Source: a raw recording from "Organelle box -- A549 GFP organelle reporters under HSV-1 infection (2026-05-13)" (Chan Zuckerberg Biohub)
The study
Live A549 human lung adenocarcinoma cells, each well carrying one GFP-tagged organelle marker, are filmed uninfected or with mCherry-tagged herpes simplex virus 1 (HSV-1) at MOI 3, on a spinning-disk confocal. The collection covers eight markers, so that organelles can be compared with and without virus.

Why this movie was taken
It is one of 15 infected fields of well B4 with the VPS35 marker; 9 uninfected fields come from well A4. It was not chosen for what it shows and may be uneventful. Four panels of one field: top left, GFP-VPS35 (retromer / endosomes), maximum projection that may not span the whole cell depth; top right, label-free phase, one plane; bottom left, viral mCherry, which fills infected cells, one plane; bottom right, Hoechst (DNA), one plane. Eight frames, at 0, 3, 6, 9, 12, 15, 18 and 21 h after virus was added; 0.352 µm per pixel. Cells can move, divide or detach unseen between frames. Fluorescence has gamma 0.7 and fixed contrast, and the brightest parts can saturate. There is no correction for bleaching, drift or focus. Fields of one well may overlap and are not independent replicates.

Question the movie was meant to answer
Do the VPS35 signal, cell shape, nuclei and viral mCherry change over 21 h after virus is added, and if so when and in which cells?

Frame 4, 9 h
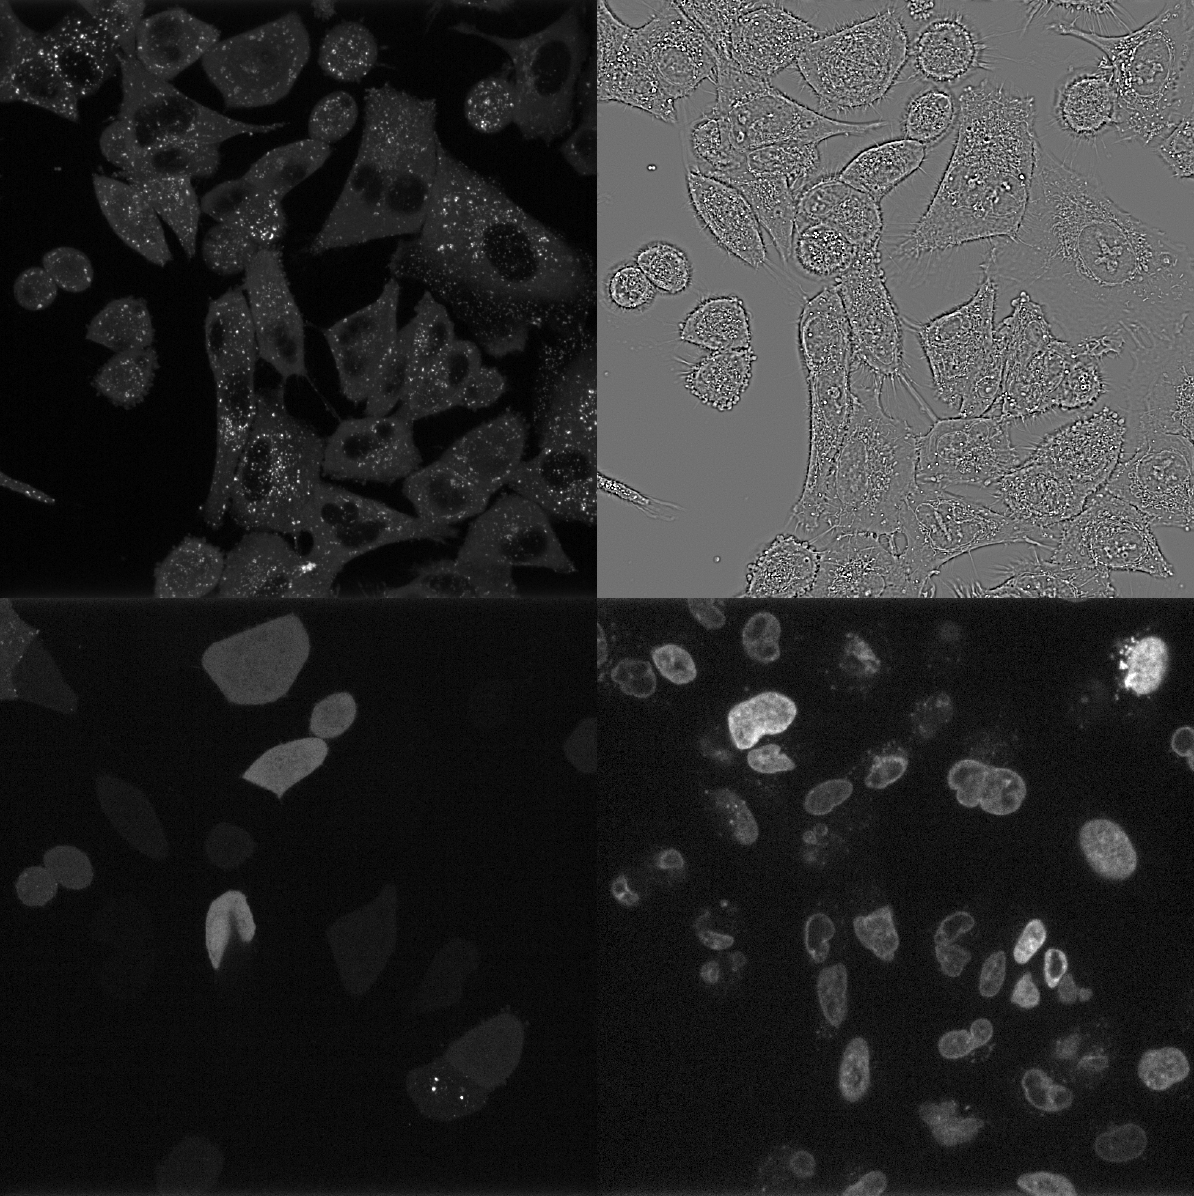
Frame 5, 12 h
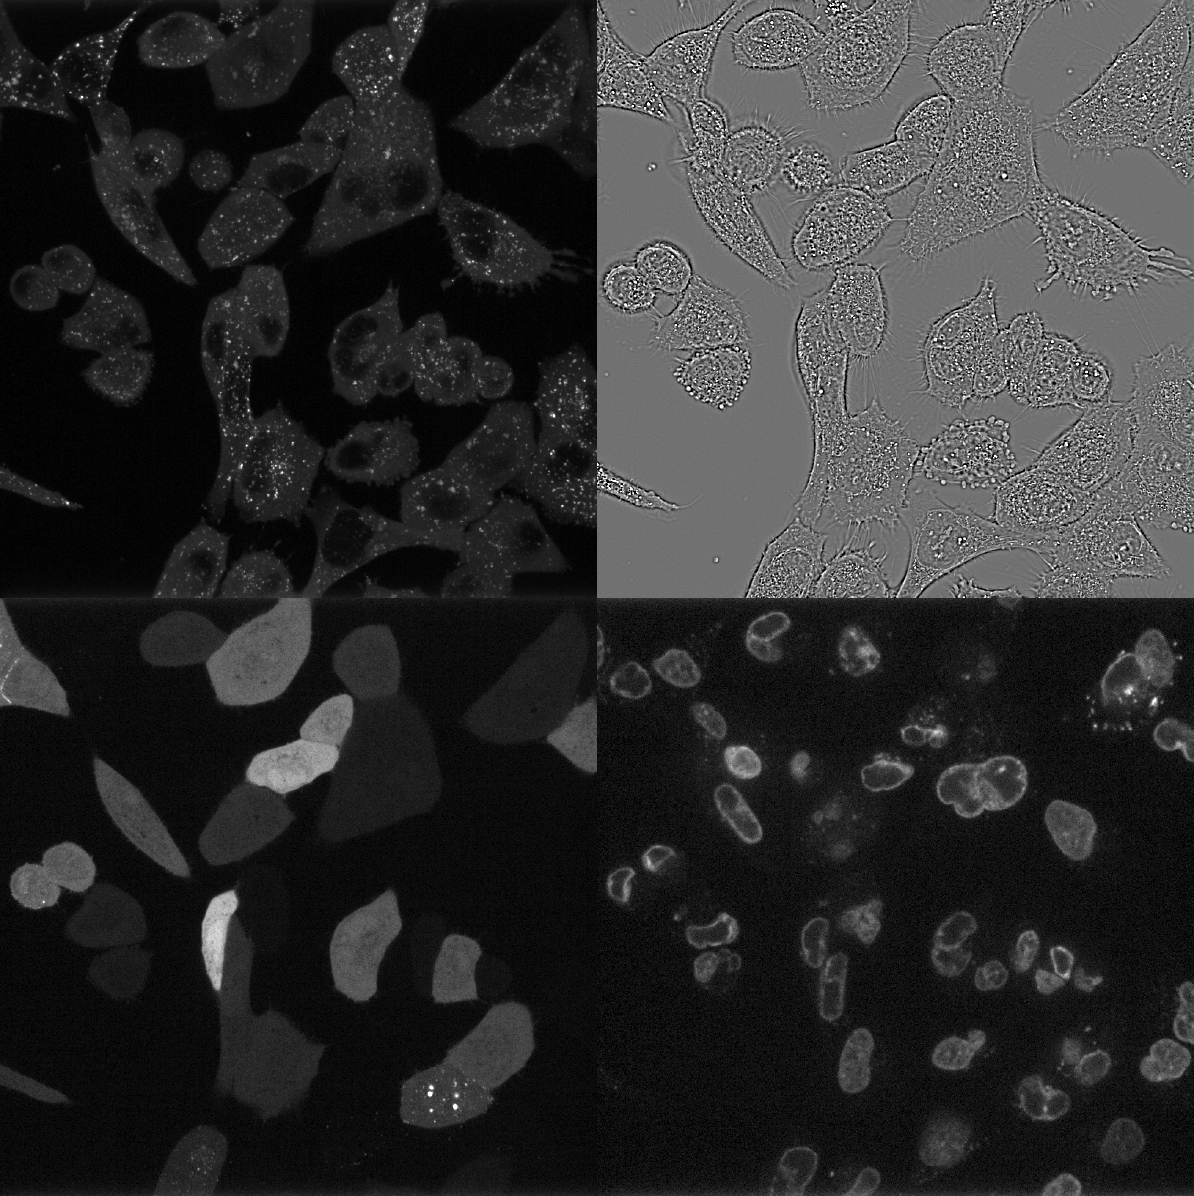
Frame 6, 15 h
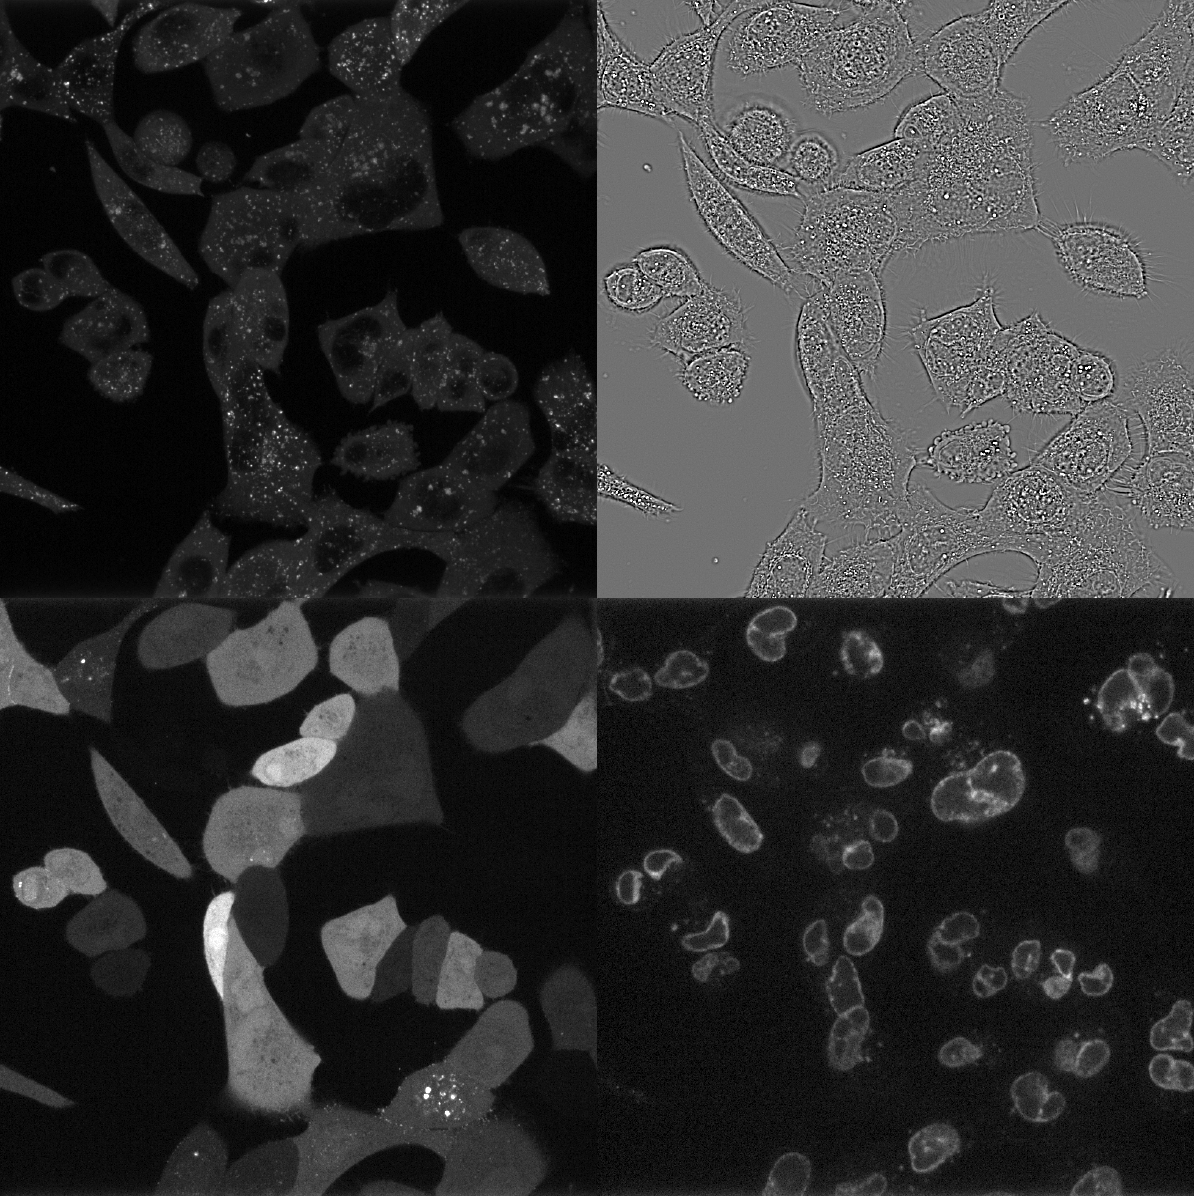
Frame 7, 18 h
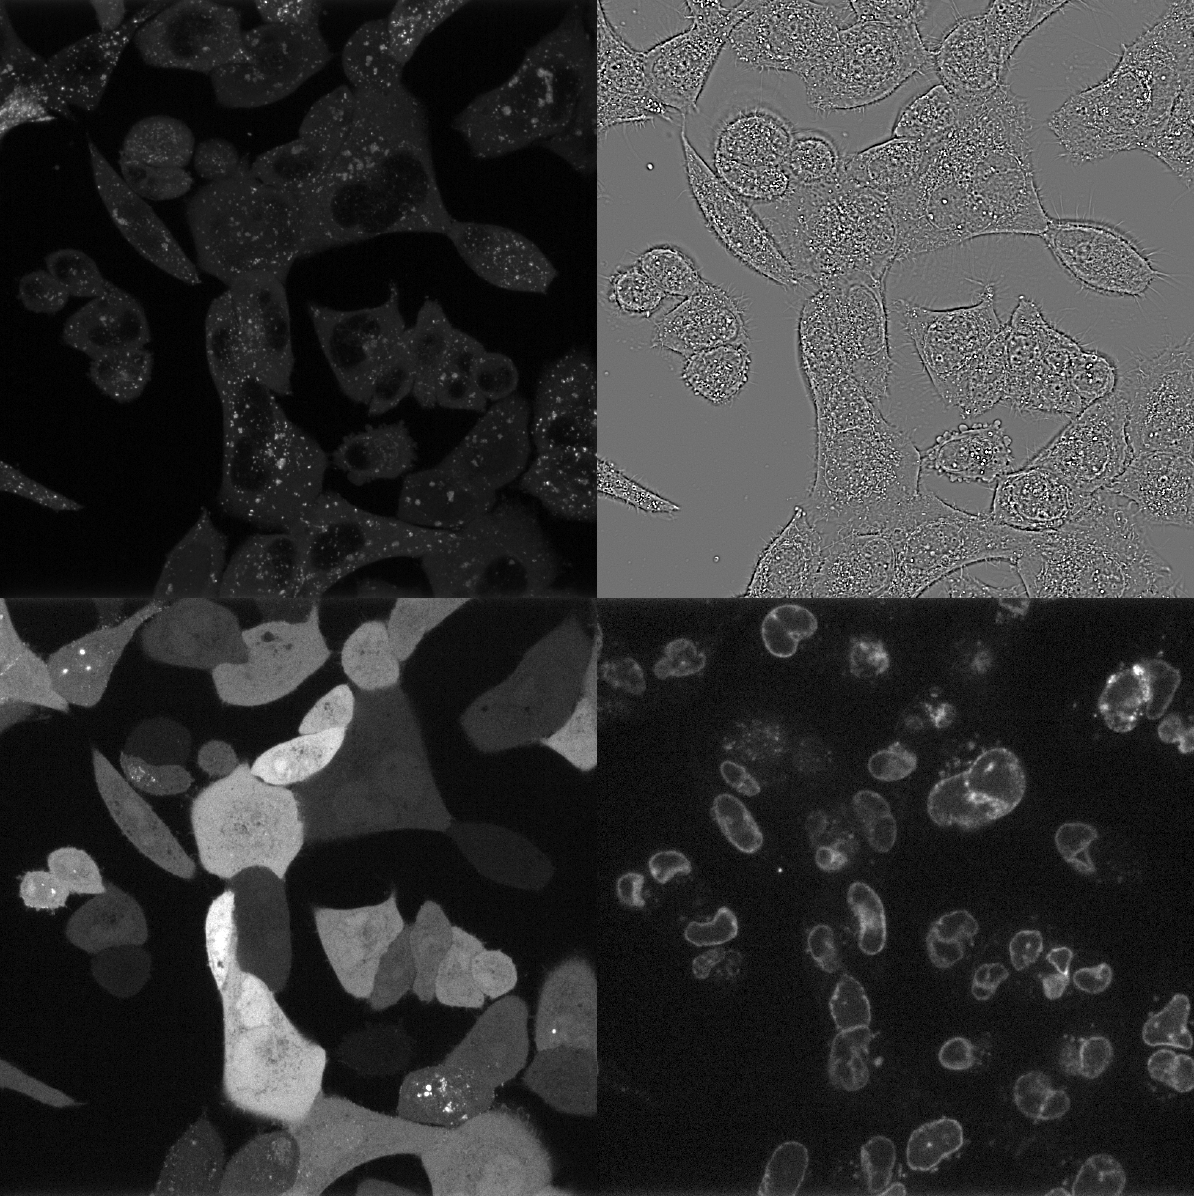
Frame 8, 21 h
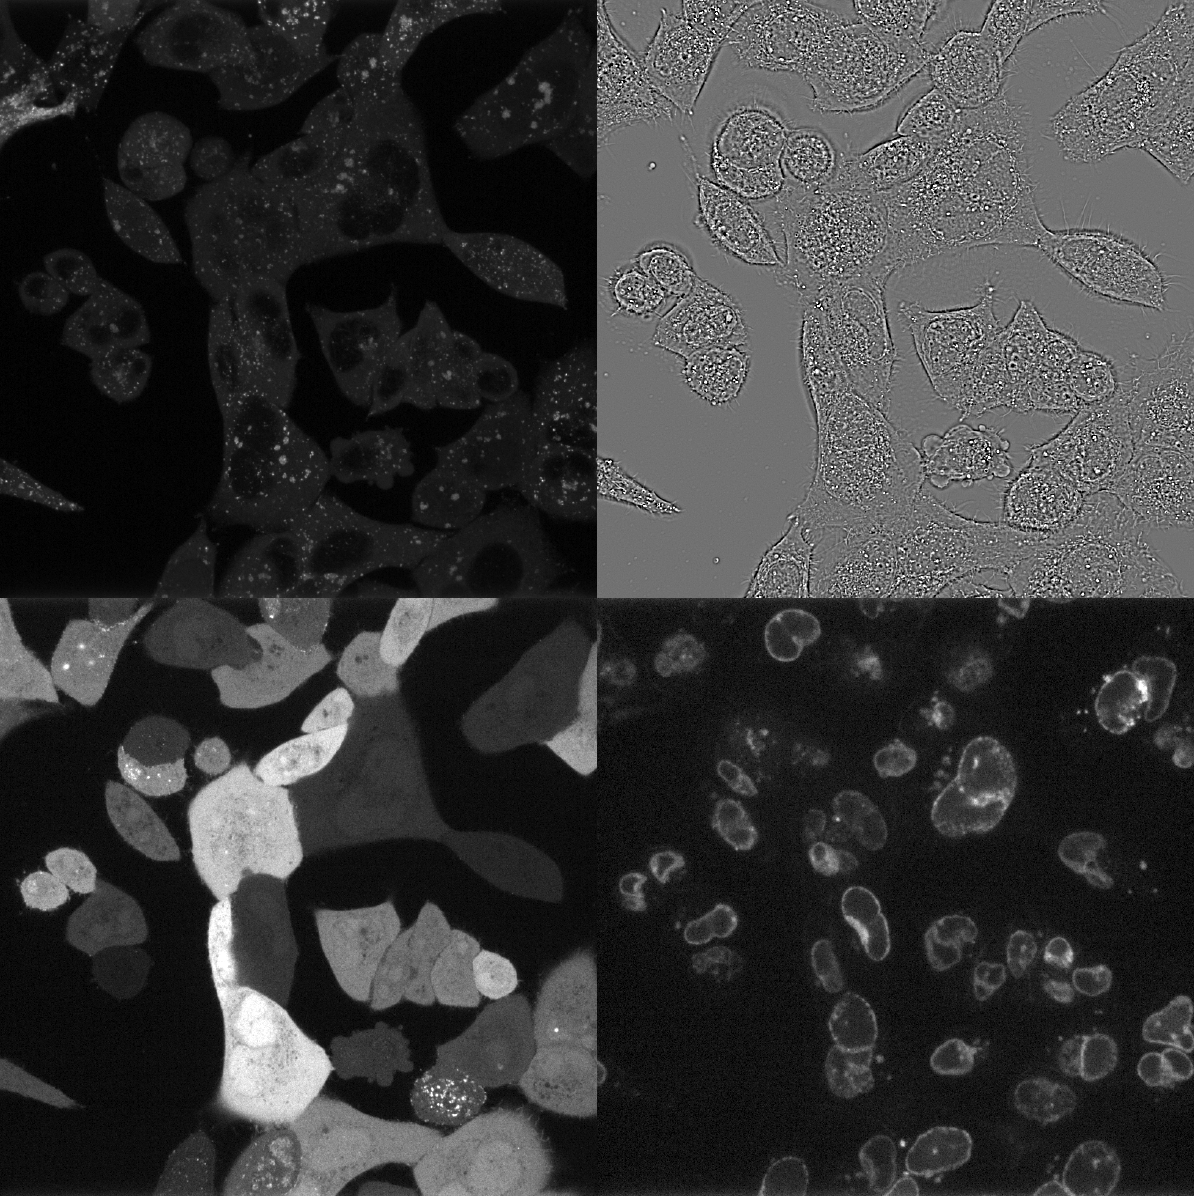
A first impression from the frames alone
The two probable fusion products are the dim cells that accelerate most. Seen: at 12 h the central cell, the broad lower cell, the bilobed-nucleus cell and the small oval cell between them are all dim in mCherry. By 18 h the central and broad lower cells, the two with two or more nuclei in one evenly filled cytoplasm, are among the brightest in the field. The two neighbours without signs of fusion stay dim to 21 h. No bright cell disappears into either accelerating cell, so simple mixing does not explain the rise. Known: HSV-1 can fuse infected cells, and expression depends on genome number and cell state. Inference: fusion may lift a slow infection by pooling viral genomes, adding fresh nuclei or supplying viral transactivator to a less advanced nucleus. The reverse is also possible, because cells with strong expression display more fusion glycoprotein. There are only two cases.

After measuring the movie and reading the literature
Two merged cells brighten; cause is untested
Two cells that seem to have merged became much brighter with viral red signal than similar cells in their field, but in neighbouring fields 2 of 9 similar cells without visible merging gained more than one of them, so merging may be only a coincidence.

Whether fusion raises viral expression cannot be tested here: there is no membrane label, frames are 3 h apart, and only two cases were offered, chosen because they rose.

What is seen is the contrast. With gamma undone, the broad lower cell goes from 64 at 12 h to 738 at 21 h and the central cell from 74 to 589, while the bilobed-nucleus cell reaches 105 and the dim oval 82. Patch placement and clipping do not create this. A single mCherry plane could exaggerate it through thickness or focus, and the gamma display hides ratios; mCherry relative to projected GFP rises about 18-fold and 11-fold, so shape alone is unlikely, though GFP is itself uncorrected.

The lower pair's merging is well supported. Two nucleated cells with a gap at 9 h share an even cytoplasm at 12 h. mCherry was near background at 9 h, so merging preceded the steep rise. The central cell is weaker, its nuclei being fragmented before any boundary vanished.

The comparison is mixed. In 17 cells matched for 12 h level over four fields of one well, no non-suspect of 15 beats the lower cell by 12-18 h gain and 2 of 15 beat the central cell. Both suspects in the top four has probability 0.044 for random picks, but these were not random. By 12-21 h fold, 2 of 15 beat lower and 3 of 15 beat central; of all 35 non-suspects, 12 and 13 do. So 'accelerate most' holds for absolute gain in this field, with one clipped bright cell unresolved, and not for fold.

Fusion is not required for a steep rise: six of six zoomed risers, in the main field and all three other infected fields, show no sign of it, including a spindle cell going from 41 to 767. Nor is multinuclearity sufficient: two multinucleate cells go only from 58 to 69 and 68 to 180. But this does not show that unfused cells rise as often as fused ones.

I favour ordinary variation (about 70%), with a fusion effect at about 15%. The nearest paper opened, PMC5671993, already reports onset spread above 3 h in single cells with mCherry HSV-1 and a correlation of onset with level. PMC5962101 calls HSV-1 fusion rare. I found no before-and-after fusion comparison, so that narrow question remains open. It needs shorter intervals, a membrane label and unfused controls chosen before their outcome is known.

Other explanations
1. Fusion lifts expression by pooling genomes or transactivator (about 15%). For: the ranking above, merging first in the lower pair, no bright donor lost. Against: steep rises without visible fusion, slow multinucleate cells, n=2. Mechanism untested.

2. High expression drives fusion (about 5%). Against: the lower pair merged by 12 h from near-zero mCherry at 9 h; fusogen below reporter detection is possible.

3. Shape, thickness or focus in a single mCherry plane (about 5% as main cause). mCherry/GFP still rises from 12 to 21 h, 1.04 to 18.4 in lower and 1.25 to 14.2 in central. GFP is a projection that falls with time and is not bleach corrected, so this control is rough.

4. Passive mixing from a bright neighbour (about 5%). The left spindle and the bright cell above persist beside the suspects.

Separately, fusion itself may be unreal: about 10% for the lower pair and 40% for the central cell. Binucleate-looking cells occur in the uninfected field.

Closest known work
Nearest opened: PMC5671993 (passages). Time-lapse of mCherry HSV-1 in single cells. Same: wide onset spread (more than 3 h at MOI 5), a correlation of onset with level, and cited work linking genome number to expression. Differs: first 10 h, Vero, no fusion comparison. Left as new: only whether fusion changes the slope, which these data do not settle.

PMC5138200 (opened, passages): genomes initiating expression per cell. Differs: HDAC inhibitors, no fusion; genome number did not predict progeny.

PMC5962101 (opened, passages): says fusion rarely occurs in HSV-1 infection; salubrinal-induced syncytia increase with MOI, suggesting infected cells prefer each other. Differs: Vero, fixed, drug-induced, no expression kinetics.

PMC13556964 (opened, passages): review of syncytial HSV-1; passages seen do not give expression rate after fusion.

Not opened, abstracts only: PMC6570482, PMC10374626, PMC10901367 (single-cell heterogeneity); PMC1779275 (fusion-from-without needs no viral protein expression).

No paper found compares HSV-1 reporter slope before and after fusion; the search was limited to titles and abstracts.

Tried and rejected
Multinuclearity as a proxy for fusion: rejected. The bottom main-field pair as a third fusion: even at 18 h (266-313) but with a dip to 287 at 21 h, so uncertain; 12-18 h gains +252 and +248, left out of the ranking. Main mid2 nears its neighbour's level at 21 h (287 and 279), so late merging there is not excluded; it is not used as an unfused case. Binucleate cells in B_4_9 (13 to 493) and B_4_11 (23 to 578) also rise steeply, but when they became binucleate is not established in the first; the second has two joined nuclei in one outline at 9 h. These could favour either reading.

Six tracks in a check fell on wrong cells and were remeasured; B_4_11 'c' stayed bad and was dropped, as were main mid3/mid4 (same patch at 12 h), two other tracks and a B_4_8 binucleate cell (112 to 465 at 18 h, +353, uneven patches). Moving the patches showed edge sensitivity in the B_4_9 cell at 12 h (12-68) and in the B_4_8 small cell at 18 h (320-600). The earlier verdict 'not supported' was narrowed to 'cannot tell' because the matched ranking leans towards the claim.

